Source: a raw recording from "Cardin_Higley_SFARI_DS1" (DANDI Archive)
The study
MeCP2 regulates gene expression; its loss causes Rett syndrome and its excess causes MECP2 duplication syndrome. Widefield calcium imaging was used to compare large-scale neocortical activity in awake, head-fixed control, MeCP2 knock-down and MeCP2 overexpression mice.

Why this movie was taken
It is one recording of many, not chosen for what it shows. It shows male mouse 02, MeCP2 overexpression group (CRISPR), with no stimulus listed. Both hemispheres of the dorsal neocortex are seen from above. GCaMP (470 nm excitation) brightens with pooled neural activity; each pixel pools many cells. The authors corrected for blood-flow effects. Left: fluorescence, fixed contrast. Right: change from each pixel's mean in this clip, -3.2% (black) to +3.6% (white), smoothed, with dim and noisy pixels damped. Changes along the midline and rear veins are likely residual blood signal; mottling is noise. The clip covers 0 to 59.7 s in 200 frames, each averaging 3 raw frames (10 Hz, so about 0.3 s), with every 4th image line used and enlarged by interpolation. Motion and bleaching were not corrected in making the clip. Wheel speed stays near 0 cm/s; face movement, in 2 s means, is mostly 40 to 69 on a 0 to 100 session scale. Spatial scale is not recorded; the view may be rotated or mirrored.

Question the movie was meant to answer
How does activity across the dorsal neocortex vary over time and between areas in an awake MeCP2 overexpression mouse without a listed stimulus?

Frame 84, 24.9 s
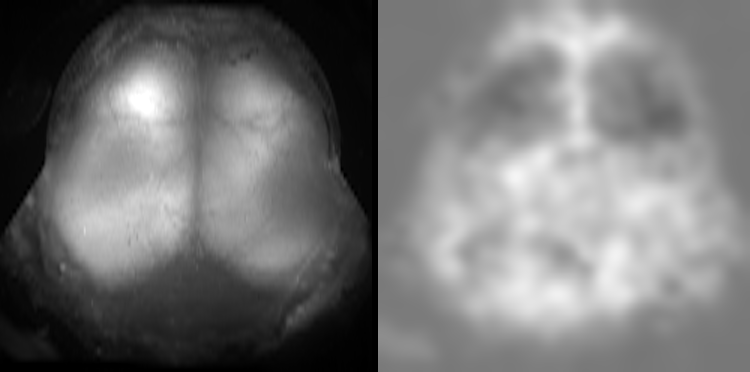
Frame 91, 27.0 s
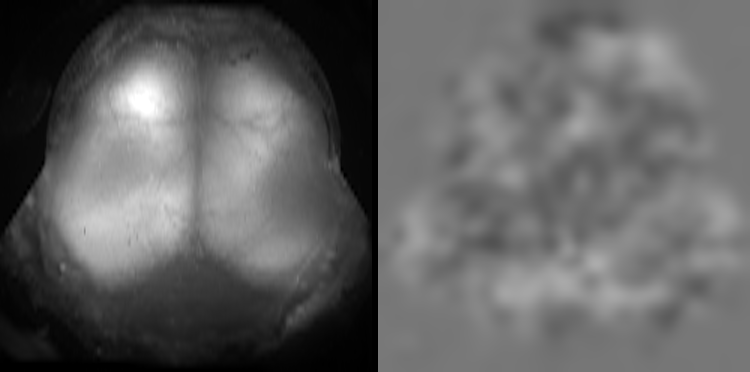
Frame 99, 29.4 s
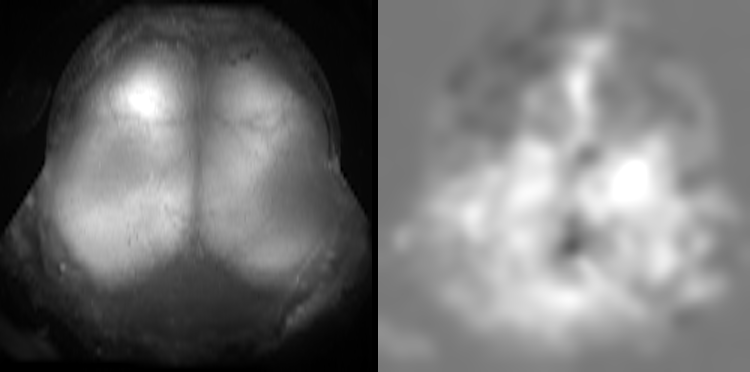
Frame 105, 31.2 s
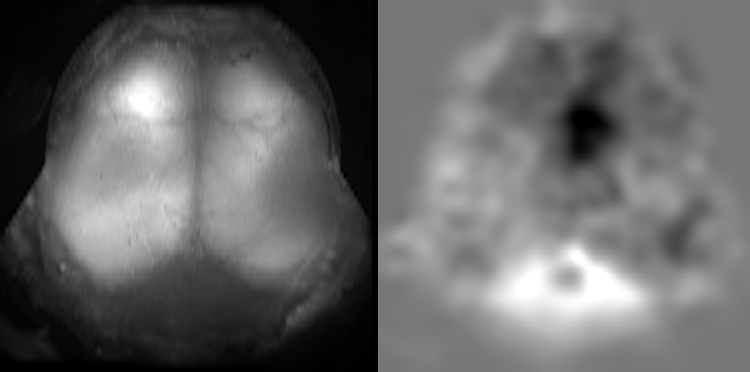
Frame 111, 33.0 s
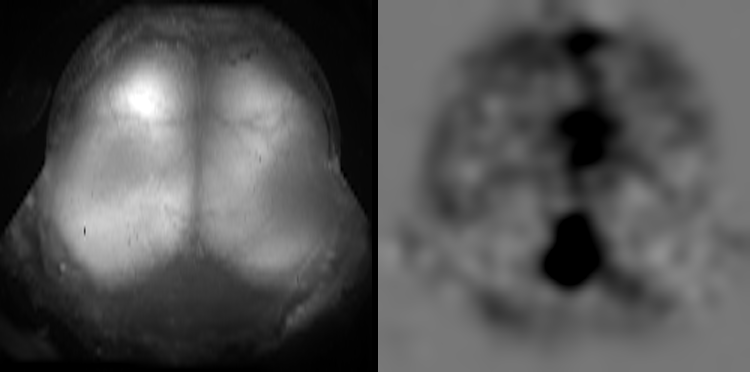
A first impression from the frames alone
Repeated central-posterior surges stop at a similar front border and leave paired frontal islands low. Seen: at 24.9 and 57.6-57.9 s central and posterior cortex rises together on both sides. The rise ends at a similar front border, with a matching frontal patch in each hemisphere near or below average. Weaker versions appear at 29.4 and 53.1 s. The recurring border suggests a network boundary rather than noise. Inference: sensory and medial areas may share a thalamic or callosal drive that motor cortex misses. Before 57.6 s the frontal low came first, which argues against the surge suppressing it. Caution: the frontal islands are outlined by a bright rim and midline that look vascular, and from other work arousal-linked blood signals can have opposite signs in sensory and frontal cortex.

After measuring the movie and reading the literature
Rear-cortex surges largely skip paired frontal areas
In one minute from a quiet awake mouse, four named bursts of brain-surface signal filled the middle and back of both hemispheres and left much the same pair of frontal patches low, which looks like weak coupling of the frontal areas rather than their being silenced.

Three tests this finding most needs could not be run: the blood reference channel, an atlas fit and control mice. What follows concerns one minute of one mouse, plus five comparison movies.

The first reader saw central and posterior cortex rise together while two frontal patches stayed low. The pixels confirm this in 4 of 4 named events. Central-posterior cortex rises 2.5-3.5% at 24.9, 29.7 and 57.6-57.9 s while the frontal patches stay between about -0.3 and +0.5%; 53.1 s is a small version. With equal areas compared, the low regions overlap at 0.81 on average, against at most 0.59 in 1000 draws of non-event frames. The edge itself is not fixed: across eight surges it moved between about 111 and 177 px. 'Low' depends on the clip mean: against the moment before, the frontal minimum rose slightly at 57.6 s.

Repeated frames, clipping, motion and added light do not explain it. Averaging and smoothing blur the edge and hide changes within 0.3 s, but the untreated left panel gives the same time courses.

The low frontal region is also present when surge frames are left out, and in both halves of the clip. The two frontal patches follow each other closely and posterior cortex loosely. They sometimes rise alone, and sometimes join the surge. At posterior peaks they are slightly above chance, not below. I infer weak coupling rather than silencing. Two separate modules is a stronger reading, and one result speaks against it: in the same mouse's other movie frontal cortex follows the posterior signal closely at lower strength. A shared thalamic or callosal drive is untested.

Blood remains the main doubt. Rim, midline and sinus rise with the surge, dark tissue behind cortex rises too, and opposite frontal blood signals are published (PMC11209646). Most peaks last 0.3-0.9 s, brisk for blood.

In five other movies front is weaker than posterior at 44 of 45 peaks, below half at 34, including both knock-down mice. Clear paired islands recur in only one, the same mouse. Nothing ties this to overexpression.

No paper of this dataset was found. The nearest opened, PMC5648115, shows a strong front-back split under anaesthesia that is absent when awake; PMC6510533 shows bilateral ongoing activity. What is left as new is a per-event example in one awake mouse: real, but of a known kind.

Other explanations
1) Residual blood signal as main cause (about 20%; may contribute more). For: midline and sinus most variable; rim and sinus r 0.71; rim, midline and sinus rise with the surge at zero lag (r 0.64-0.72); opposite-sign frontal blood signal with arousal is published (PMC11209646). Against: border lies in parenchyma; 9 of 10 peaks have FWHM 0.3-0.9 s, one 2.1 s. Not excluded without the reference channel.
2) Same activity at lower frontal gain (about 35%, overlapping with weak coupling): fits the same mouse's second movie; fits this clip less well because frontal share ranges from -0.31 to +0.44 across 10 peaks.
3) Surges suppress frontal cortex (<5%): at 10 peaks frontal is +0.23 against a shift null of -0.02 +/- 0.15; zero-lag correlation +0.45. Two of four named events are slightly negative (-0.14, -0.06) but within that null.
4) Motion (about 1%): a check.
5) Additive light (about 2%): right frontal brightness 18.5k is close to parietal 19.9-20.4k yet rises far less.
6) Clipping, duplicates or dead pixels (about 1%): checks.
7) Averaging, smoothing or clip-mean reference: 3-frame averaging, 5-px smoothing and damping can blur the edge, hide spread within 0.3 s and give a smooth border; the clip mean sets the sign of 'low'. They cannot by themselves make a repeating island inside bright tissue; the undamped left panel shows the same ROI traces.
8) MeCP2 overexpression effect: unsupported; both knock-down mice also show weaker frontal response.
9) Drowsiness or arousal shift: open; face vs posterior r -0.27 over 30 bins.

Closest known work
Nearest: PMC5648115 (opened, passages read): widefield GCaMP6, awake and anaesthetized mice. Same: regional networks from spontaneous activity and left-right coupling, with a front-back split of cortex. Differs: strong split under ketamine/xylazine delta activity, not seen in awake mice; no per-event border. Left as new: only a per-event example in one awake overexpression mouse.
PMC6510533 (opened, passages read): ongoing activity is bilateral and multi-area without obvious body movement in the example; secondary motor cortex is less bilateral during task engagement. Differs: measures left-right symmetry, not front-back decoupling.
PMC11209646 (opened, passages read): arousal-related voltage covers sensorimotor to visual cortex, about zero in lateral motor cortex; haemodynamics negative in frontal cortex. Supports the vascular rival. Differs: pupil correlation, voltage.
PMC11116703 (opened, passages read): posterior-medial coactivation dominates deep anaesthesia, less when awake. Differs: component analysis.
PMC5328594 (opened, passages read): spontaneous motifs linked to single neurons; no frontal border in passages read.

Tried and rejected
Whole-image registration gave vertical shift vs front-back contrast r -0.79; applying only the dF map to the mean image reproduced the same shift at four event frames, and vessel-scale registration lost the correlation (0.13). Frontal suppression at peaks: not found. Face movement: weak link. Rim and midline delay: none at 0.3 s resolution, so lag cannot separate vessels from scatter. The uniform-surge null of a check (Dice 0.02) was too lenient and is replaced by the equal-area null of a check. Peak-selection bias was tested with held-out sites and does not explain the gap in this clip. Atlas registration could not be done.

